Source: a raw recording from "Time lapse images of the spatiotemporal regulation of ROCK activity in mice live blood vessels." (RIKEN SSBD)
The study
Subcutaneous arterioles of living mice were imaged by two-photon microscopy before and after focal laser ablation, using FRET biosensors for ROCK, ERK or PKA, or a calcium sensor in smooth muscle. Some mice received drugs or PBS.

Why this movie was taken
It is one of several PKA-sensor ablation recordings; no drug is listed. It shows one optical plane, 145 x 36 µm (0.284 µm/pixel), with 38 frames 5.01 s apart (0 to 187 s). Top: total sensor fluorescence (grey, structure only) and second-harmonic signal of collagen or striated muscle (blue, inferred). Bottom: FRET/CFP ratio relative to baseline, blue 0.8 through green 1.05 to red 1.3 (higher means more PKA activity); dim where signal is weak, grey where a detector saturated. Frames 1-10 are baseline. Frames 11-13 are black; the ablation is inferred to fall in this pause and was not filmed. Imaging resumes at frame 14 (66 s). Many cell types carry the sensor. The ratio is uncalibrated, unreliable in burned tissue and flowing blood, and sensitive to focus or plane shifts, which are not corrected. Oblique streaks in the lumen are probably moving blood cells.

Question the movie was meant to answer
Do PKA activity and the vessel's appearance differ before and after focal laser ablation, and if so where and when?

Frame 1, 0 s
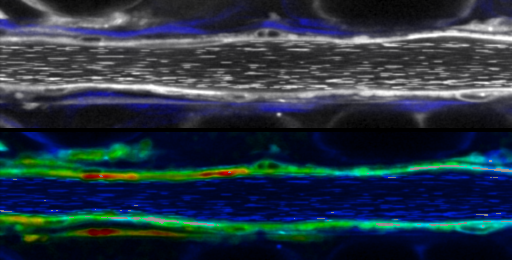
This small arteriole is at rest, open and carrying blood. The plane cuts it lengthwise: two thin walls, probably endothelium lined by about one layer of smooth muscle, enclose a lumen roughly 13 µm wide. Short streaks aligned with the vessel fill the lumen, as expected from fast-moving blood cells, so the ratio there says nothing about PKA. Collagen, seen by its second-harmonic signal, runs along the outer wall, and the large dark profiles with thin rims are probably adipocytes.

In arterioles generally, smooth muscle sets calibre by balancing contraction, driven by calcium and ROCK, against relaxation. Signals such as prostacyclin or β-adrenergic agonists raise cAMP, and the PKA it activates favours relaxation, partly by restraining RhoA-ROCK signalling. Laser injury will test whether PKA activity shifts in the wall, how far from the damage, and whether the vessel changes calibre.

Before injury, the wall is intact and fairly even in width, with no local constriction. PKA readout is uneven: a few elongated segments of the wall and a perivascular strand toward one end are high, while much of the rest is intermediate or lower. This probably reflects differences between cells or cell types, although the uncalibrated ratio and wall saturation limit comparison.

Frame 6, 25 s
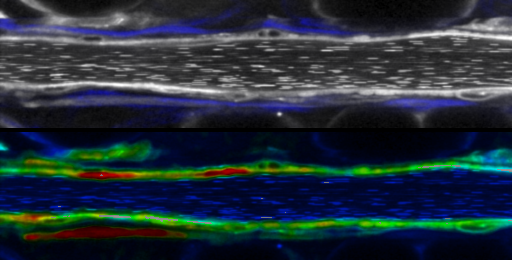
The arteriole is still in its resting state: the lumen stays about 13 µm wide, the wall is continuous, and the streaks persist, so smooth muscle tone and blood flow show no obvious change.

The PKA readout does creep upward, mostly over the first 10-15 s. The strand outside one wall reads high along more of its length, and wall at the opposite end moves from lower to intermediate values. No injury has occurred, so this is not a wound response. A small rise in cAMP-PKA activity is possible, but a measurement drift is at least as likely: fewer wall pixels saturate, and small structures beside the wall change outline, suggesting a slight plane shift. Any change after ablation must exceed this drift.

The highest segments keep their positions along the vessel, which supports lasting differences between cells or cell types rather than passing bursts of PKA activity.

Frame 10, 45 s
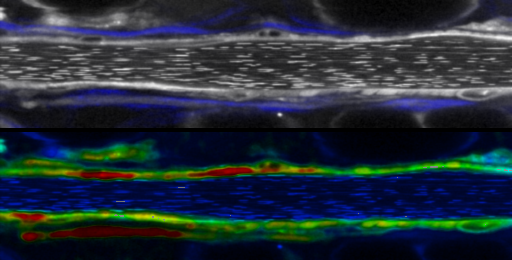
The arteriole stays at rest through the last baseline frame: the lumen remains about 13 µm wide, both walls are continuous and streaks still fill the lumen, so neither tone nor flow visibly changes before injury.

The PKA readout keeps creeping up, more slowly and unevenly. The high wall segment beside the paired dark profiles lengthens from about 13 to 16 µm and a short new high patch appears beyond it, and one end of the opposite wall becomes high, while another high segment on the first wall barely changes. Unequal cell responses could explain this, but so could a slow plane shift, since the wall texture opposite also changes by 45 s. Across the whole baseline, perivascular cells outside the wall drift up by about 5-7% too, which favours a measurement drift over a signal confined to the vessel.

These high segments run along the vessel. Smooth muscle usually wraps around an arteriole and endothelium lies along it, so they are possibly endothelial, though one plane cannot settle this.

The pre-injury reference is therefore an open vessel with patchy, slowly rising PKA readout.

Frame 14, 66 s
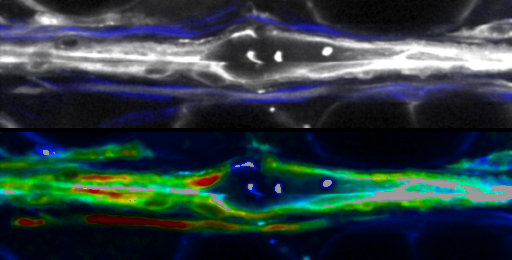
By the time imaging resumes, the arteriole has clamped down on both sides of a short open pocket. In both the near flank, on the side of the lesion, and the far flank, across the pocket, the walls meet and thicken, and the vessel's outer width falls from about 17 to 9-11 µm. The collagen on one side of the vessel hardly moves inward; on the other side it is drawn in about 1.5-3 µm, less than the 4-5 µm the wall itself moves, so a gap opens between them. The surrounding fat and collagen also slide about 2 µm along the vessel. The plane has therefore not stayed fixed, but a wall pulling away from its collagen points mainly to contraction. The streaks are gone and a few compact bodies, probably blood cells or debris, sit in the pocket, so flow has probably stopped or nearly so.

The injury is probably at the pocket's edge, where intensely fluorescent, low-ratio material caps a disrupted wall. Smooth muscle there may be too damaged to contract, while neighbours probably constrict through calcium and ROCK.

PKA readout does not rise throughout: one pocket shoulder and the perivascular strand remain high, while the far flank is close to its last baseline level and only its outermost end reads lower. Saturation and wall rearrangement prevent matching cells to baseline, so a PKA fall is unproven.

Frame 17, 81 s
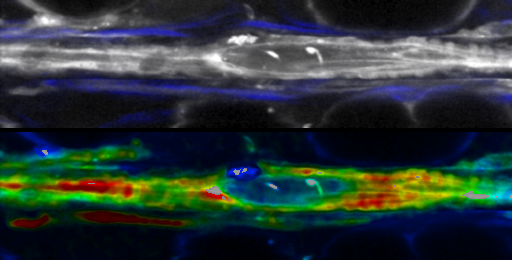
Constriction is now spreading into the pocket that had stayed open. Its lumen narrows from about 12 to 8 µm and its far end shortens, while the outer wall draws away from collagen and the far flank roughly keeps its width. Contraction fits this best, though the hazier lumen and new wall texture suggest some plane shift too. It weakens my earlier idea that muscle around the pocket was too damaged to contract. From 71-76 s the far flank's outer edge is scalloped into bumps about 3-4 µm apart, as expected if wrapping smooth muscle cells, cut across, bulge as they shorten. The compact bodies move only a few micrometres between frames, so blood is nearly static.

The clearest PKA change is in the far flank, where the readout climbs frame by frame from intermediate to clearly raised with high patches, including wall that was not saturated at 66 s. The shoulder behind the lesion splits: its high patch on the lesion's side fades by 76 s, while the opposite half climbs. A cAMP-raising signal such as prostacyclin or adenosine could act on the flank, perhaps opposing constriction, but falling saturation and newly exposed cells could exaggerate the rise.

The low-ratio lesion material thickens into a granular clump, probably debris or trapped blood cells, possibly including a platelet plug; its ratio is unreliable.

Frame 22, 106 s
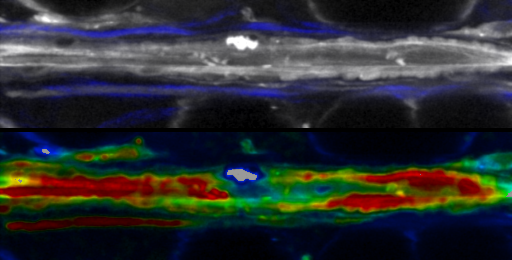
The arteriole is evening out from an open pocket between closed flanks into one narrow channel through the wound and far flank. In the far flank the walls part from about 86 s, the lumen reaches about 6 µm at 91-101 s and is 4-5 µm at 106 s, and compact bodies from the blood appear there from 86-91 s. The outer width there grows from about 9 to 11 µm, which supports real reopening, although a plane shift could exaggerate it. The pocket meanwhile narrows from about 8 to 5 µm, and the bright plug at its near end breaks into fragments. Far-flank muscle may be relaxing while the wound still tightens, or the narrowing pocket may squeeze trapped blood into it. The near flank shows only a faint seam, and the visible far end stays pinched. The bodies drift without streaking, so flow remains sluggish.

PKA readout climbs in both flanks, filling in between patches rather than sweeping as a clear wave. The lesion side of the near shoulder turns high again, so its earlier fall was transient. Wall beside and opposite the lesion stays low to intermediate. The rise now exceeds baseline drift, and perivascular cells just outside the wall stay near their baseline readout, so bleaching or a detector change across the field is unlikely to explain it. It accompanies reopening in the far flank but is as strong in the near flank, which hardly opens, so it does not by itself predict relaxation. The lesion clump grows to about twice its 71 s size; accumulating platelets or other blood cells could explain this, but its ratio remains unreadable.

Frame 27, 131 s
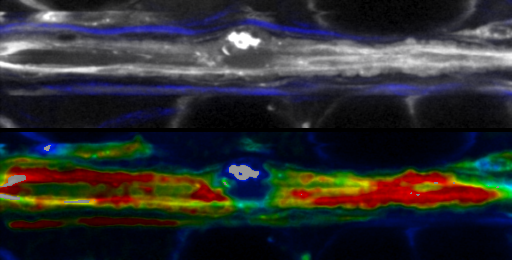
The flanks now swap behaviour. In the far flank the channel that had reopened narrows from about 5 µm to a slit, the walls meet by 131 s, and the outer width shrinks modestly, so smooth muscle there has probably tightened again. As it narrows, compact bodies step back from the far flank toward the wound by about 20 µm between 101 and 121 s, if they are the same ones, so trapped blood seems to be pushed back. In the near flank a hazy channel opens gradually beside the wound from about 111 s and widens to 4-5 µm along the flank by 126 s. Between 121 and 126 s its contents, and those of the pocket, turn abruptly darker, as if fluid with fewer fluorescent cells or less debris had entered. At the same time the pocket at the wound re-expands, rounding out beneath the lesion clump and bowing the wall toward the collagen. Blood entering from the near side, or pushed back by the closing flank, could distend a weakened wall, though a tilted plane could mimic part of this exchange. A cluster of compact bodies stays at the pocket's near edge, so flow is still not restored.

PKA readout remains high in both flanks, the one opening and the one closing. PKA activity may oppose constriction, but here it does not prevent it. The pocket reads low or dim because it contains mostly fluid, so it does not show a PKA fall.

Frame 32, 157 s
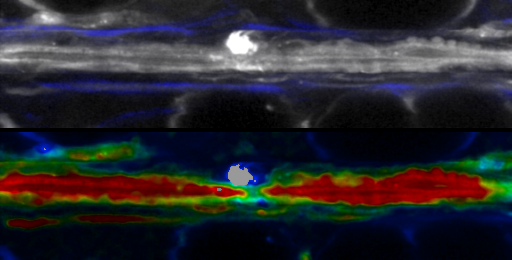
The arteriole now closes along most of its visible length, so the earlier exchange between flanks gives way to a shared constriction. The near flank closes from its wound end outward: the stretch beside the wound shuts by 136 s while the channel farther out is still about 5 µm wide, which briefly isolates the pocket. The pocket then collapses between 136 and 142 s, and the outer near channel is a slit by 147 s, with a modest fall in outer width. Collagen and adipocyte outlines shift little, favouring contraction over a plane change. The far flank keeps its scalloped edge and only a thin slit near its far end. The lesion clump enlarges from about 24 to 33 µm² as the pocket empties and moves slightly inward with the wall, and bright material bridges the collapsed pocket at 147-152 s. A growing plug of platelets and other blood cells, or debris compacted by the closing wall, could do this; with the lumen shut, flow is probably blocked.

PKA readout becomes high almost continuously in both flanks, including intermediate wall beyond the wound, but stays low to intermediate in a narrow waist under the clump. Much of the flanks now sits at the top of the display range, so any further rise there would be hidden. Wall filling the former lumen exaggerates the spread. High PKA activity again accompanies constriction, so it may be a brake that contractile signals override.

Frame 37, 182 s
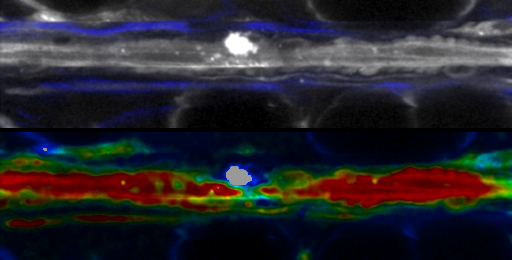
The sealed arteriole loosens slightly on one side only. In the half of the near flank next to the wound, the slit gives way from about 167 s to a hazy channel roughly 3 µm wide; farther out the seam does not change. Small compact bodies gather there by 177-182 s, suggesting that some blood or debris has re-entered. Outer width barely grows and the wall texture changes, so a plane shift may account for part of this. No streaks return, so flow is still not restored. The far flank stays constricted and scalloped. Opposite the clump, the wall brightens along roughly 25-30 µm; debris or blood cells sticking to it, or a folded wall, could cause this.

PKA readout remains high in both the loosening and the closed flank, so it again fails to predict calibre. It looks level, but much of both flanks is at the top of the display range, so a true plateau cannot be told from a continuing rise. Small intermediate spots in the near flank coincide with the reopened channel and its contents, so they are not clear PKA falls. On the far side of the wound, the high zone thins and breaks up after 172 s. Signalling may be fading in injured cells there, but dimming wall or plane change could do the same.

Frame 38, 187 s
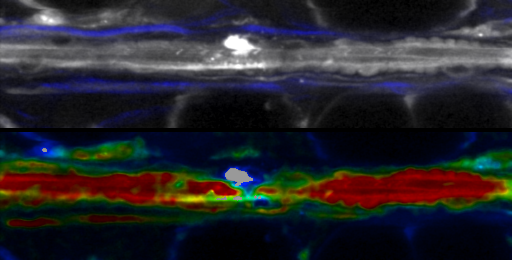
The arteriole ends the recording mostly constricted, with the near flank still loosened beside the wound into a hazy channel about 3 µm wide. One of the compact bodies there is now a short oblique streak, and a neighbour blurs, so blood cells or debris may be moving again; several others stay compact. This is one frame, and the lesion clump and adipocyte outlines change too, so tissue motion or a plane shift could contribute. It hints at a trickle, not restored flow. The far flank stays tight, with scalloped edges and only a thin central seam.

PKA readout stays high in both flanks, with fewer maximal areas in part of the near flank, and low to intermediate in the waist beneath the clump, where new wall saturation makes it less readable.

Overall, injury is followed by rapid constriction within the unfilmed gap, then fluctuating calibre, while PKA readout rises over tens of seconds, mainly in the flanks, until much of the wall reaches the top of the display range. Perivascular cells at both ends of the field do not share the rise, which argues for a signal in the wall. A delayed cAMP-PKA brake on contraction would fit, but wall thickening and plane shifts may inflate the rise, and PKA does not predict which segment opens.

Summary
Arteriolar smooth muscle sets calibre by balancing contraction, driven by calcium and ROCK, against relaxation, which cAMP-PKA generally favours, partly by phosphorylating and inhibiting RhoA in coronary muscle (PMC5344336). From 0 to 45 s this arteriole was open, with a lumen about 13 µm wide and blood cells streaking through it. PKA readout was patchy and drifted upward before any injury.

By 66 s, after the unfilmed ablation, the walls had closed on both sides of a short pocket at the probable wound and flow had apparently stopped. Constriction reached the pocket by 81 s, and the far flank's edge was scalloped from 71-76 s. The far flank partly reopened from about 86 s to a 6 µm lumen, then closed again by 131 s as the near flank opened to 4-5 µm. Most of the visible vessel was shut by 157 s. The near flank loosened slightly beside the wound from about 167 s, with a possible trickle at 187 s. The lesion clump roughly tripled in area between 71 and 157 s, possibly as a platelet plug.

PKA readout climbed in both flanks after 66 s until much of the wall reached the top of the display range by about 147-157 s, so a later plateau cannot be confirmed. It stayed lower beneath the lesion clump. A delayed brake on contraction is plausible but unproven.

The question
The movie answers this partly. The vessel's appearance clearly differs: it is open with streaks at 0-45 s, and constricted with a bright lesion clump and nearly static blood from 66 s onward. The wall pulls away from the surrounding collagen, which supports contraction, although collagen on one side is drawn in 1.5-3 µm and the tissue slides about 2 µm.

PKA readout also differs, rising mainly in both flanks between 81 and 157 s and staying high to 187 s, beyond the baseline drift. Perivascular cells at both ends of the field drift up in the baseline but do not share the later rise, which argues against bleaching as its main cause. It is not raised throughout: wall beneath the clump stays low to intermediate, and the perivascular strand was already high by 45 s. Of two companion PKA recordings, one shows a comparable but smaller wall rise over about two minutes and the other only a slight one. Wall thickening, saturation and plane shifts could inflate the rise. The onset was not filmed, and without a sham control, cause cannot be established.

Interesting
1. The flanks changed calibre out of step between 106 and 131 s, despite high PKA readout in both. In conscious mouse ear arterioles, spontaneous calcium and wall movements are nearly synchronous between muscle cells (PMC4188025), so this looks more local. Local contractile signals may override PKA, or trapped blood may shift between segments, as bodies drifting back toward the wound suggest. Confidence is moderate for the calibre changes and low for the cause. Volumetric imaging with calcium and PKA sensors, with and without PKA or ROCK inhibition, would test this.

2. The far flank's outer edge became scalloped within about 10 s of imaging resuming, with bumps 3-4 µm apart, and stayed so even while its lumen partly reopened; the near flank stayed smoother. Wrapping smooth muscle cells may bulge as they shorten, perhaps more strongly there. I am moderately confident of the bulging but not of the difference, which plane position could create. A membrane-labelled smooth muscle reporter in three dimensions would show it.

3. A narrow waist beneath the clump kept a low to intermediate readout between high flanks. Injured cells may lose sensor, ATP or cAMP signalling, or low-ratio blood cells may fill the collapsed pocket. Confidence is low because burned tissue is unreliable. A phosphorylation-dead PKA sensor, a viability dye, a platelet label and a forskolin challenge would separate these.

